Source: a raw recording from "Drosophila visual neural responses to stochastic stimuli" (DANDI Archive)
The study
The authors altered ion channel expression in single cell types of the fly motion-detection circuit, to ask how the timing of excitatory and inhibitory inputs relates to the speed tuning of the direction-selective cells T4 (light edges) and T5 (dark edges). Mi4 is one of the inhibitory inputs to T4.

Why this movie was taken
It is one of many recordings in the collection and was not chosen for what it shows. The label, T4T5_GC6f_Mi4, suggests a genetic control: Mi4 driver, no manipulation. A living female's optic lobe is imaged by two-photon microscopy (930 nm); T4 and T5 carry GCaMP6f, brighter as calcium rises. Left: fluorescence, fixed contrast. Right: dF/F against each pixel's 25th percentile in this clip, black -32.3%, white +508.1%, dim pixels damped. The clip covers 0 to 59.69 s (195 frames), the first 780 of 12762 raw frames, four averaged per frame, so faster changes are blurred. Times assume 13 Hz; the series header says 3 Hz, taken to be an error. Frames appear already motion-corrected, so black margins and jumps can occur. Horizontal stripes or uniform flicker are probably stray stimulus light. Visual stimuli were used in the session, but what was shown during this clip is not stored. Scale not recorded; orientation uncertain.

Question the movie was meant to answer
Does the calcium signal in T4 and T5 of this control fly change during the minute, and if so where and when?

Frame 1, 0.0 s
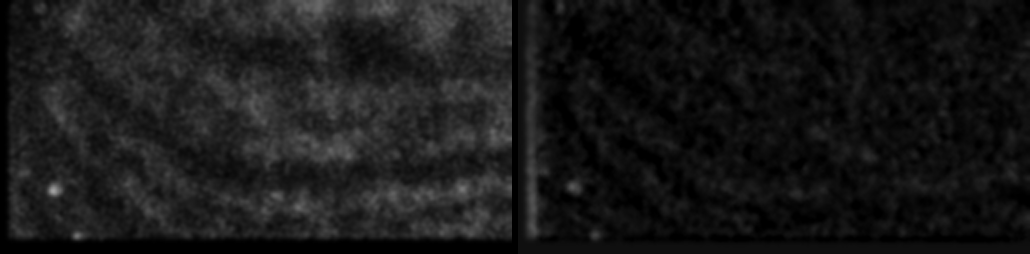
T4 and T5 are the fly's first strongly direction-selective neurons. T4 dendrites in the medulla read moving light edges and T5 dendrites in the lobula read dark ones; each class has four subtypes, whose axons sort into four lobula plate layers by preferred direction. A T4 cell compares inputs from neighbouring points in visual space: excitation from Mi1 and Tm3, with differently timed, spatially offset inhibition from cells such as Mi4. The study alters ion channels in single input types to ask whether their timing sets speed tuning. This fly, probably an unmanipulated Mi4-driver control, shows the circuit's ordinary behaviour.

GCaMP6f outlines stacked, curved bands of T4/T5 neurites separated by darker neuropil. The bands are probably axon terminals in lobula plate layers, though some could be dendritic layers, and the frame cannot separate T4 from T5.

The population now looks quiet: the bands have modest fluorescence, and dF/F is near the low end of its scale throughout them, so calcium is close to each pixel's baseline for this clip. That baseline is relative and does not prove silence. Two compact bright spots beside the bands could be boutons, neurites in cross-section or autofluorescence; the dF/F strip along the margin is probably a motion-correction edge effect.

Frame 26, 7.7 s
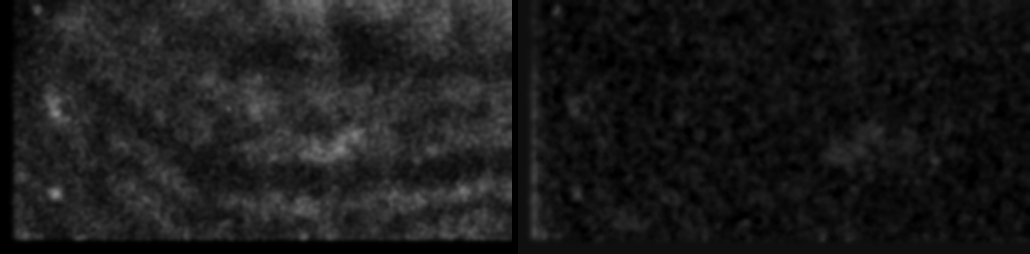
A small group of T4/T5 neurites has raised its calcium after several seconds of quiet. GCaMP6f stays near baseline along the bands through 6.5 s. By 7.7 s, a short stretch of one middle band is brighter, with a matching modest dF/F patch, while the next band across the dark gap barely changes. A second, smaller stretch near the far end of the curved bands also brightens, with a weaker dF/F rise.

T4/T5 axons keep the retina's map within each layer, so activity confined to part of one band is what an edge crossing a few neighbouring columns in one subtype's preferred direction would produce. Excitation would then outlast or outweigh inhibition from cells such as Mi4, opening calcium channels. That is a guess: the stimulus is unknown, and spontaneous activity could look similar. Movement alone is less likely, since neighbouring bands do not brighten together. The compact spot beside the bands persists without a clear rise, which favours a static source.

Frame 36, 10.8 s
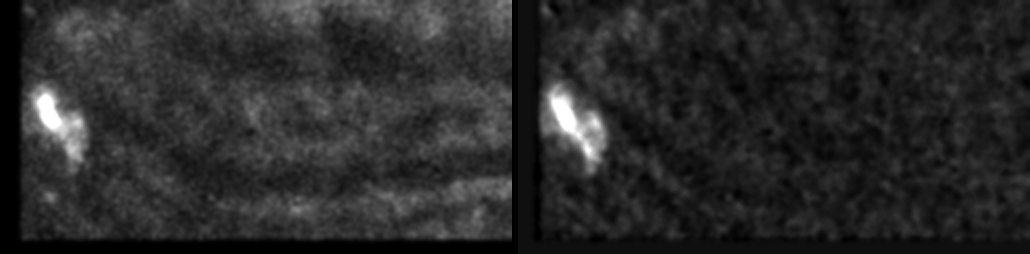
A few T4/T5 neurites at one edge of the field now undergo a large, fast calcium rise, while the earlier, weaker patch in the middle band has faded back toward baseline. A thin oblique process shows first, faint at 9.8 s and clear at 10.2 s. By 10.8 s, GCaMP6f near-saturates part of that line and a neighbouring lobe lights up, with dF/F near the top of its scale.

The sequence fits a neurite and its attached arbor or boutons loading with calcium through voltage-gated channels, probably after strong depolarisation. A preferred-direction edge reaching that point in the retinal map could do this, and a uniform glow that has been climbing since about 8 s, probably stray display light, suggests the screen was brightening at the time. Spontaneous activity is not excluded by this one event. Tissue movement may contribute: the margin shifts, and the lower compact spot dims.

The event begins at the far end of the curved bands, in the small stretch that had already brightened at 7.7 s, so that stretch belongs to active neurites.

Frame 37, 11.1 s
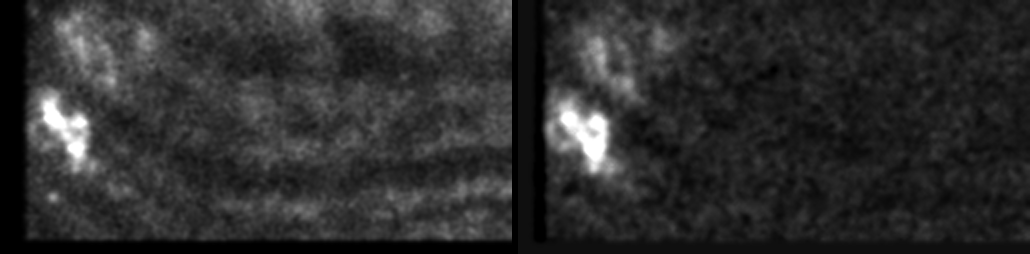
The calcium rise at the edge of the field now spreads within the first neurite group and recruits a second one. The lobe beside the oblique process, only moderately raised at 10.8 s, now reaches the top of the dF/F scale, while the high signal at the upper end of the process has shrunk to a smaller spot. A separate set of roughly parallel strands just above brightens moderately, and the curved bands stay near baseline.

Calcium arriving at the lobe after the process fits depolarisation opening channels across connected branches or neighbouring terminals. The second group, rising later, could be adjacent columns reached by a moving edge, but co-active neurons without any stimulus would look similar.

The margin shifts again, so movement may contribute. However, the lower compact spot has regained brightness while the active neurites stay bright, which weakens a focus change as the sole cause. Saturation hides the true peak.

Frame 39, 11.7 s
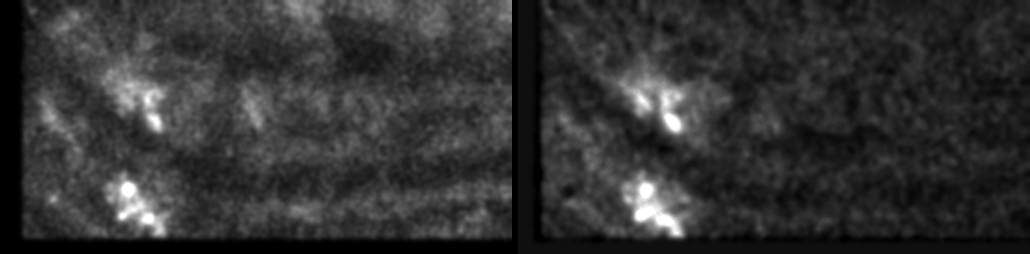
The calcium signal now travels along the T4/T5 bands, passing from one small group of neurites to the next. The lobe that saturated at 11.1 s falls to a moderate level by 11.4 s and is mostly back near baseline by 11.7 s. Meanwhile a separate cluster farther along the same curve lights up, then reaches the top of the dF/F scale. The strands above do the same in parallel, their activity moving inward to a compact, bright terminal-like spot.

Because these layers keep the retinal map, successive neighbours firing briefly is what a moving edge crossing adjacent columns would produce. The stray-light glow climbs from about 8 to 12 s, and other flies of this dataset become active at about the same time with a similar glow, so visual drive is much more likely than a spontaneous wave. A brightening display would favour T4, though the signal cannot name the cell. Two bands advancing together could be layers tuned to different directions, both driven by oblique motion, or a dendritic and an axonal layer.

My earlier idea of calcium spreading through one connected arbor now looks less likely than sequential recruitment of neighbours. Tissue shift is also a poor explanation, since the lower compact spot and quiet bands barely move.

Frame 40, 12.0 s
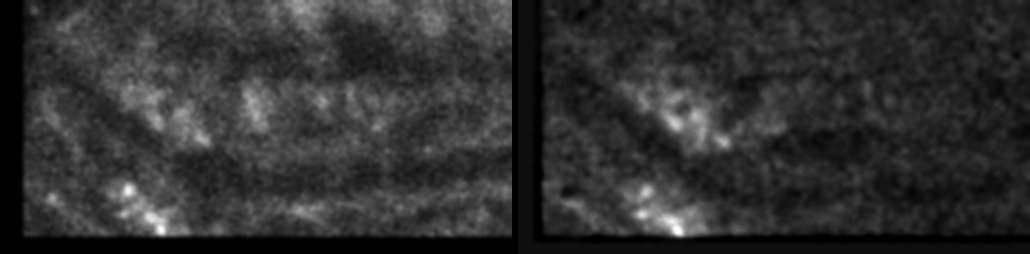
The activity keeps passing inward along both T4/T5 bands, but each group of neurites now responds more weakly. In the upper band, the terminal that saturated at 11.7 s has fallen to a moderate dF/F without shifting position, while small spots just beyond it brighten, the farthest now lying where the band bends toward its straighter stretch. The lower cluster dims in place too, and its strongest signal now lies at the edge of the field, so its next members may be out of view.

Falling by so much within about 0.3 s means calcium entry has probably stopped and pumps and buffers are clearing it. In T4, inhibition from cells such as Mi4 could help end the depolarisation, but this movie cannot show that. The fixed positions strengthen sequential recruitment over tissue movement. The smaller peaks could reflect weaker drive, lower reporter levels or neurites partly out of focus. The straighter bands beyond remain mostly near baseline.

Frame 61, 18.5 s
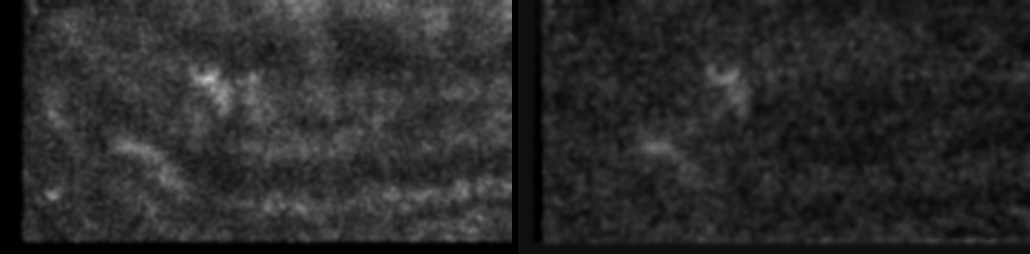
The travelling activity has ended, and a weaker, slower calcium rise is building in different T4/T5 neurites. The wave first recruits its last visible members at 12.3 s, one at the inner end of the upper band and one where the lower band leaves the field, while the clusters behind them fade. By 12.9 s only a faint residue remains at those two places, as expected if the wave was passing out of view.

From about 13.8 s a small branched group on the inner side of the upper band brightens weakly and waveringly, and is strongest at 18.5 s. A thin strand on the labelled band just inside the lower active one appears faintly by 16.3 s, wavers, and is clear by 18.2–18.5 s. Both reach only modest dF/F, and neither visibly advances.

A slow, stationary rise does not suggest the same edge sweeping past. The stray-light glow is high and steady here, so a large change in display brightness is not driving it either. It could reflect weak sustained depolarisation, a slow local stimulus or spontaneous activity. A small focus change could also sharpen the strand, although the compact spot barely moves. The strand's band took almost no part in the wave, so neighbouring bands here respond to different drives.

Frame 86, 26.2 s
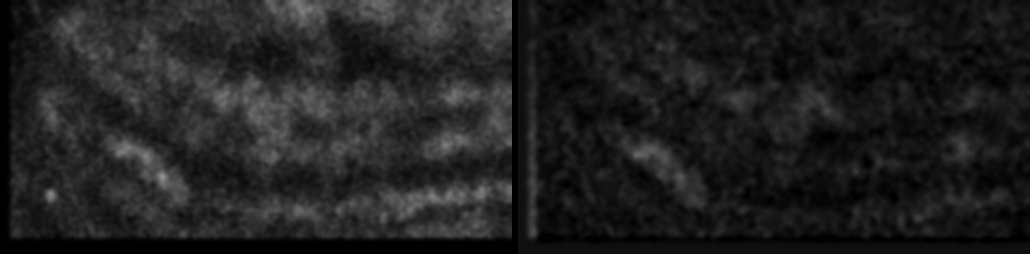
After several seconds of quiet, the T4/T5 neurites fire a second travelling calcium wave, weaker than the first but in the same direction. The branched group and the strand have lost their calcium rise by 19.7 s, and the bands stay near baseline through 22.2 s. At 22.8 s a compact group at the far end of the curved bands brightens strongly. The oblique process follows at 23.1 s, its lobe at 23.4 s, the next stretch of the outer band at 23.7 s and a bright spot where that band leaves the field at 24.6 s, while a looser group in the upper band fades sooner. At 25.5 s a row of spots in the lower band's straight stretch flashes. The strand and branched group brighten again, the strand most clearly at 25.8–26.2 s.

Neurites retracing the first wave's outer band in the same order is what another edge moving the same way would produce. This time the stray-light glow falls, from about 21 s, which also darkens the gaps between bands. That would suit a dark edge and T5, whereas the first wave came with brightening. T4 and T5 cells of the same preferred direction share a lobula plate layer (PMC5582866), so one band serving both waves is expected of axon terminals. Whether the late flash and the strand belong to the same sweep is unclear.

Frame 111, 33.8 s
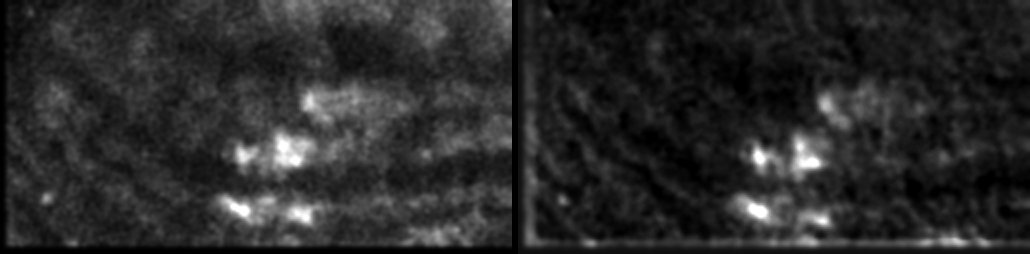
The T4/T5 population falls quiet, then fires a third calcium wave, this time from the straight stretch of the bands back toward the bend. The strand loses its signal by 28.6 s, and dF/F stays near baseline through 31.4 s. At 32.3 s a group in the middle band near the straight end rises, with a weaker, diffuse rise at the far end of the curved bands that soon fades. At 32.6 s compact groups in the middle and lower bands are bright along the straight stretch. By 33.8 s those have largely faded, and groups nearer the bend are at or near the top of the scale, joined by a weaker patch in the band above, which has also moved toward the bend.

This runs roughly opposite to the two earlier waves, as reversed motion across the retinal map would produce. The stray-light glow climbs again from about 32 s, so a light edge is the likelier drive, which would favour T4. If these are different layers from those active before, they could be subtypes with different preferred directions, though the stimulus and layer identities are unknown. Near-aligned advance in two bands and the change in light together make spontaneous activity an unlikely cause. The margin shift and faint outlines along the curved bands suggest slight tissue movement, too small to explain these clusters.

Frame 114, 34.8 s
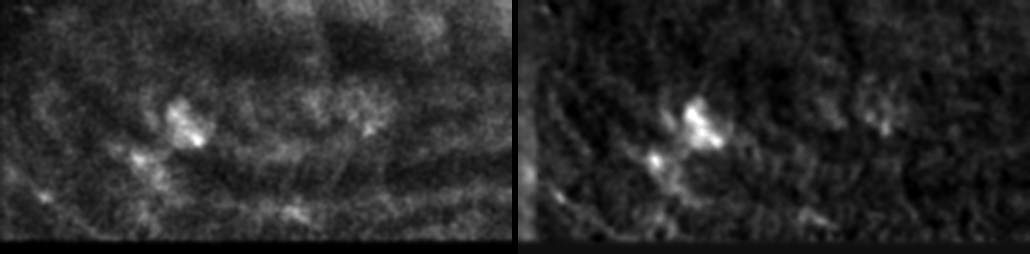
The third wave now rounds the bend in the T4/T5 bands, recruiting new neurites as those behind it clear their calcium. At 34.2 s the lower band's signal weakens and spreads toward the bend. By 34.5 s fresh groups in the middle and lower bands show moderate dF/F where there was little before, and by 34.8 s the middle group reaches the top of the scale while the lower signal has moved farther round the curve. The earlier clusters have mostly faded in place, leaving a weak spot in the lower band. This supports a moving visual drive across the retinal map.

The upper band behaves differently: its bend-side end dims first, the part away from the bend brightens until 34.5 s, then the whole patch weakens. It may be another layer with different direction preference or timing, but one short shift cannot establish that.

A thin process appearing beside the compact spot as the margin jumps is probably tissue movement, not calcium.

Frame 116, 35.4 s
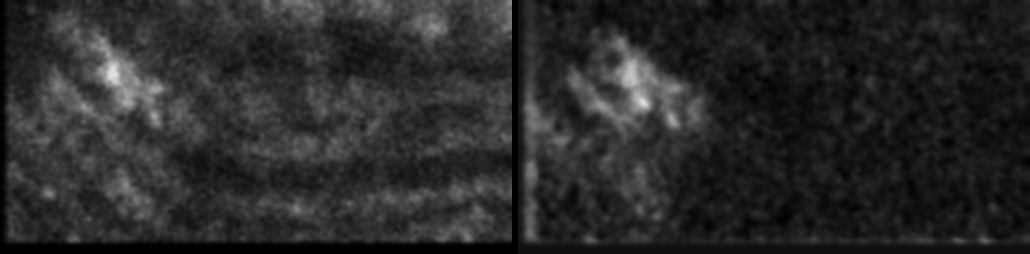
The third calcium wave leaves the bend and runs along the curved part of the T4/T5 bands, still passing from neurite to neurite. The middle-band group that saturated at 34.8 s drops to a moderate level by 35.1 s, while a branched set just beyond it reaches the top of the dF/F scale. By 35.4 s that set has faded too, and a broader, weaker group farther round the curve is active. A parallel strand on its outer side brightens alongside it, the lower band's continuation. A patch farther out, on the outermost band, rises at 35.1 s, then weakens.

The straight stretch is back near baseline, including the upper patch, so calcium is cleared soon after the drive moves on. The wider, lower signal could mean more neurites weakly driven, or averaging blur.

This path runs opposite to the first two waves. In the upper band it overlaps theirs, but on the lower side it runs mainly in the band just inside the outermost one they used (mean peak dF/F about 130% there, against about 75% in the outermost). Adjacent bands preferring opposite directions favour direction-tuned axon layers of the lobula plate, with the upper overlap unexplained. The thin process fades as the margin shifts again, supporting tissue movement.

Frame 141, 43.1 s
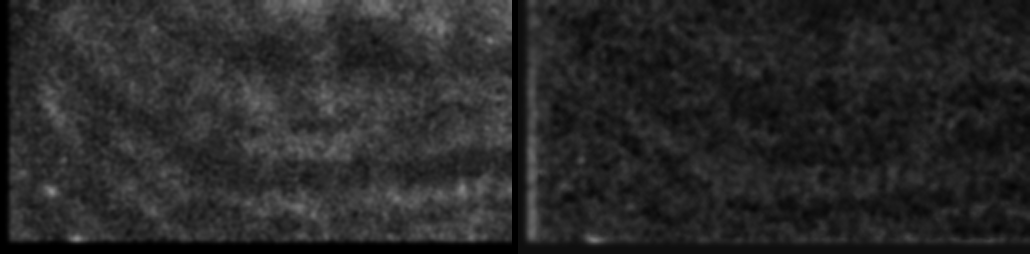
The third wave reaches the far end of the curved bands and ends, and the T4/T5 neurites then stay at rest for about seven seconds. At 35.7 s two adjoining branched groups at the far end fill with calcium, parts of them near the top of the dF/F scale. They fade through 36.0–36.3 s, and by 36.6 s almost all signal is gone. No local rise stands out through 43.1 s.

Calcium entry has therefore probably stopped across the whole visible population, with pumps and buffers restoring resting levels. An edge leaving the imaged part of the retinal map would end the wave this way. The stray-light glow meanwhile settles at a high plateau, lifting dF/F slightly and evenly everywhere, so the display probably stays bright while the cells are silent. That is expected of motion detectors, which should answer a moving change in brightness rather than steady light. Unlike after the first wave, no slow rise appears in the strand or branched group, so that rise was probably not a routine aftereffect of a wave.

The bands and the short bright process near the field's edge stay visible without a dF/F rise, so their fluorescence here is resting reporter signal or autofluorescence.

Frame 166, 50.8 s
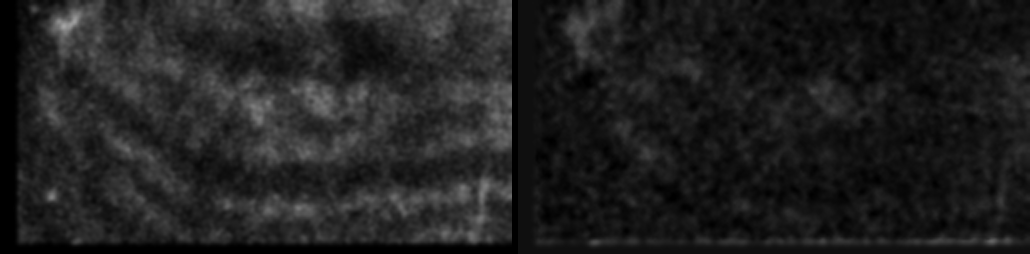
The T4/T5 neurites end their rest with a fourth travelling calcium wave, again from the bend toward the far end, then largely return to baseline. They are quiet through 45.8 s. At 46.2 s separate spots light up in the middle band near the bend, with one in the band above. A lower-band spot joins at 46.5 s, and a short upright process nearer the curve is brightest at 47.1 s. Paired patches then advance along the curved bands at 47.4 and 47.7 s and broaden at 48.0 s. At 48.3 s a compact structure at the far end approaches the top of the scale, with weaker signal along two diverging branches.

This ordered march follows the third wave's direction. On the lower side it stays in the band just inside the outermost one, which remains near baseline. That is the converse of the first two waves and suits separate lobula plate layers with opposite direction preferences. The stray-light glow begins to fall near the end of the wave, so a dark edge driving T5 is plausible, but contrast and cell type are guesses.

By 49.5 s strong activity has ended. The structure's faint return at 50.5–50.8 s may be weak calcium entry or tissue movement, since the margin shifts and a thin process appears at the straight end. The sharper contrast between bands and gaps is mainly reduced stray light.

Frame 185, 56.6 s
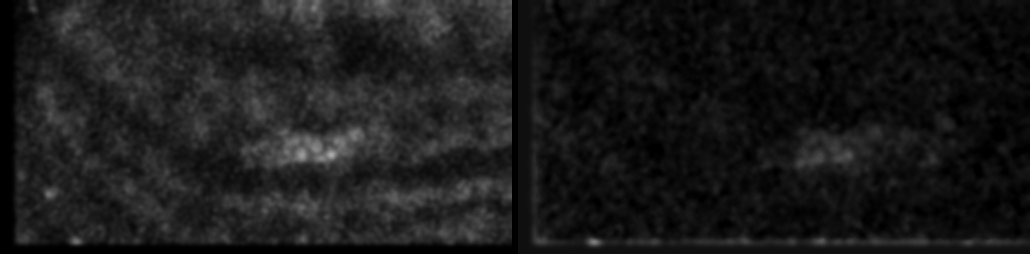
The same stretch of one T4/T5 band becomes active twice, with its neighbours staying near rest. The far-end structure loses its weak residual signal by 52.6 s. At 53.5 s a small cluster in the middle band shows a modest calcium rise, which is gone by 54.8 s. After another quiet sample at 55.7 s, a longer stretch overlapping that site brightens at 56.6 s, resolved into several small spots with moderate dF/F and weaker patches extending along the band toward its straight end.

The spots are probably boutons or fine branches of neighbouring columns depolarised together. Their confinement by the dark gap below, with the lower band quiet, suggests a single layer is being driven. That would suit axon terminals of one direction-preferring subtype, although a local dendritic response or spontaneous activity remains possible. No travelling order can be read between the two events.

The thin process at the straight end fades without any matching local wave, again favouring tissue movement.

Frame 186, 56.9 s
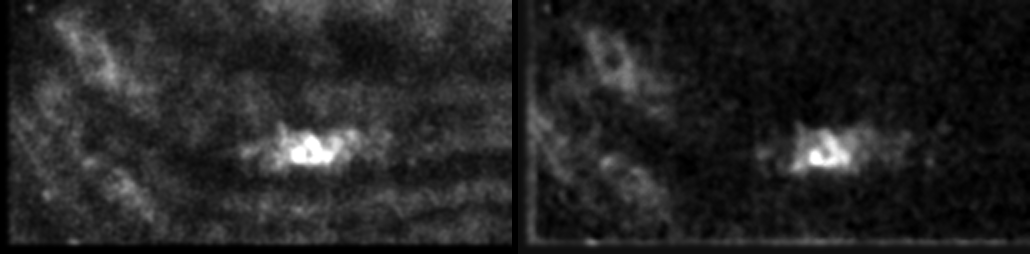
The T4/T5 neurites in the middle band now load strongly with calcium, and at the same moment distant groups on the curved bands join in. Within about 0.3 s the modest row of spots becomes a compact cluster at the top of the dF/F scale. It grows brightest within the stretch already active rather than advancing, and its small looped shape suggests branches or boutons filling together. Two separate patches on the curved bands, with weaker streaks near the field's edge, rise from baseline to moderate dF/F, while the lower straight band stays quiet.

A single narrow front crossing the retinal map would not readily reach such separate places at once. A long edge, several edges or a wide-field change could. The stray-light glow starts to climb at about this moment, as it did when the first and third waves began, so a brightening display is the likeliest trigger, though what moved is unknown. The margin shifts, so movement may add to the weaker patches, but it hardly explains the fixed cluster. My single-layer reading at 56.6 s now looks too narrow for the whole event, though it may hold along the straight stretch.

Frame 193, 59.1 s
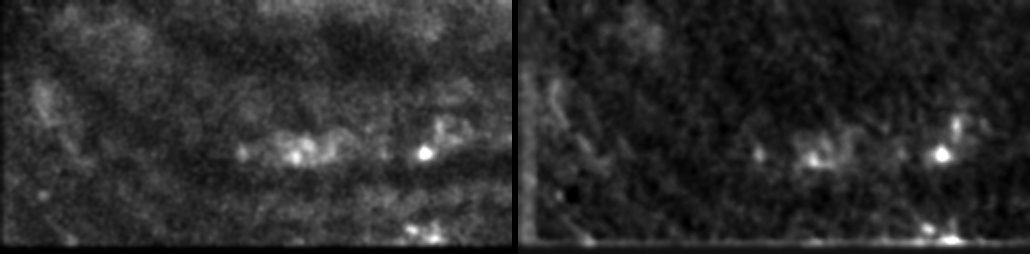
The T4/T5 neurites in the middle-band cluster hold high calcium in one place for about two seconds, then clear it as a different set becomes active. The cluster's brightest parts stay near the top of the dF/F scale from 56.9 to 58.8 s, joined by a separate spot toward the bend that peaks at 57.8 s. The cluster shrinks somewhat from 58.2 s and drops to a moderate level only at 59.1 s, while the patches on the curved bands have mostly faded by 57.8 s.

In the travelling waves, groups lost most of their calcium signal within about 0.6 s of their peak, so calcium entry here was probably sustained or repeated. A slow or stationary local stimulus could do this, as could spontaneous firing of a few cells. The fixed outline suggests the same branches throughout.

From 58.2 s a spot and branched group farther along the straight stretch, plus a pair at the field's edge, begin to rise; the spot saturates at 59.1 s as the cluster falls. No front links them, so this may be new drive rather than a wave.

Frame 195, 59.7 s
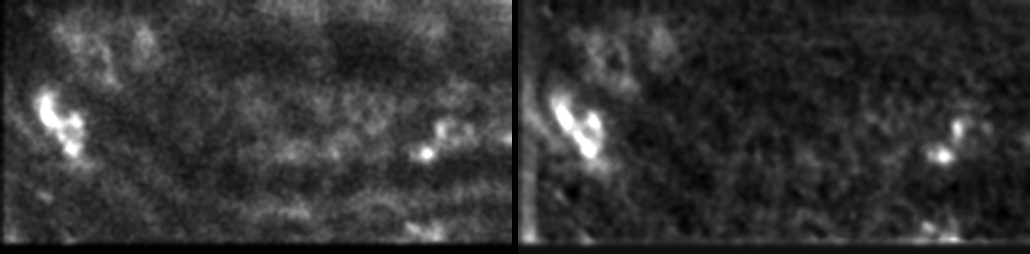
The T4/T5 neurites at the far end of the curved bands now load strongly with calcium, while the middle-band cluster returns almost to baseline. A faint trace at 59.1 s becomes a near-saturated segment by 59.4 s, with weak signal in its continuation. By 59.7 s that continuation and a side branch also saturate, forming a small fork, and a separate, looser group beyond it rises modestly.

This repeats the opening of the first wave at 10.8–11.1 s closely: the same process, lobe and looser group, recruited in the same order and again while the stray-light glow climbs. Another light edge entering from the far end would explain it, and the same neurites answering twice fits a fixed place in the retinal map. Whether the fork is one arbor or neighbours recruited in turn is still unresolved. The spot on the straight stretch stays bright, so distant groups are active together without a connecting front.

Over this minute, then, calcium does change: four travelling waves (about 10–12, 23–25, 32–36 and 46–49 s), two in each direction, and scattered local events interrupt rest. The clip ends mid-event, and without the stimulus record, visual drive is a strong inference rather than a fact.

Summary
T4 and T5 compute motion direction by comparing inputs from neighbouring points in visual space. In T4, inhibitory cells such as Mi4 help set that timing. GCaMP6f reports the resulting calcium entry in stacked bands of neurites, most likely lobula plate terminals, though some dendrites cannot be excluded.

The population rested near baseline apart from weak local rises (7.7 s). Four travelling waves followed. At about 10–12 s groups fired in sequence from the far end of the curved bands toward the bend, two bands in parallel. Slow, stationary rises came next (about 14–19 s). At 22.8–24.6 s a weaker wave took the same direction, ending with local flashes to 26.2 s. At 32–36 s a wave ran the opposite way, from the straight stretch round the bend to the far end, and at 46.2–48.6 s a weaker one again ran from the bend to the far end. Groups in the waves lost most of their calcium signal within about 0.6 s of their peak. The cells rested at 36.6–45.8 s. A fixed middle-band cluster was active at 56.6–59 s, and at 59.7 s the far end repeated the opening of the first wave as the clip ended.

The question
Yes: T4/T5 calcium changes, both locally and strongly. Whether, where and when are clear. At 0.0 s the bands are near baseline. At 11.7 s two groups on the curved bands saturate dF/F. At 33.8 s compact groups near the bend do so in the middle and lower bands. At 50.8 s activity is almost gone, and at 59.7 s the far end and the straight stretch are active together. Tissue shifts do not explain these peaks. The cause is probably visual. A uniform glow, most likely stray display light, rises around the first, third and last events and falls around the second and fourth. Other flies of the dataset show a similar glow with activity at similar times, and in one of them the direction of travel reverses at the same point. Without the stimulus record this stays an inference; T4 and T5 cannot be separated directly, Mi4's contribution is untested, and all times assume 13 Hz.

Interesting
First, direction goes with band on the lower side of the curve. The first two waves ran in the outermost band and left the next one inward near baseline (mean peak dF/F about 240% against 13%, then 90% against 19%). The fourth ran the other way in that inner band (95% against 6%), and the third did so mainly (130% against 75%). Neighbouring lobula plate layers with opposite preferences (PMC5582866) would produce this. Confidence is good for the pattern, moderate for layer identity; a layer marker with edges of known direction would test it.

Second, each direction appears once with a brightening and once with a dimming display, in the same bands. T4 and T5 cells sharing a layer would explain that. It is a guess until T4- or T5-only drivers are imaged.

Third, the middle-band cluster stays near the top of its scale for about two seconds (56.9–58.8 s), outlasting groups in the waves. Slow local drive or repeated spontaneous depolarisation could explain it. Recordings in darkness and with slow edges, plus faster voltage imaging, would separate these.

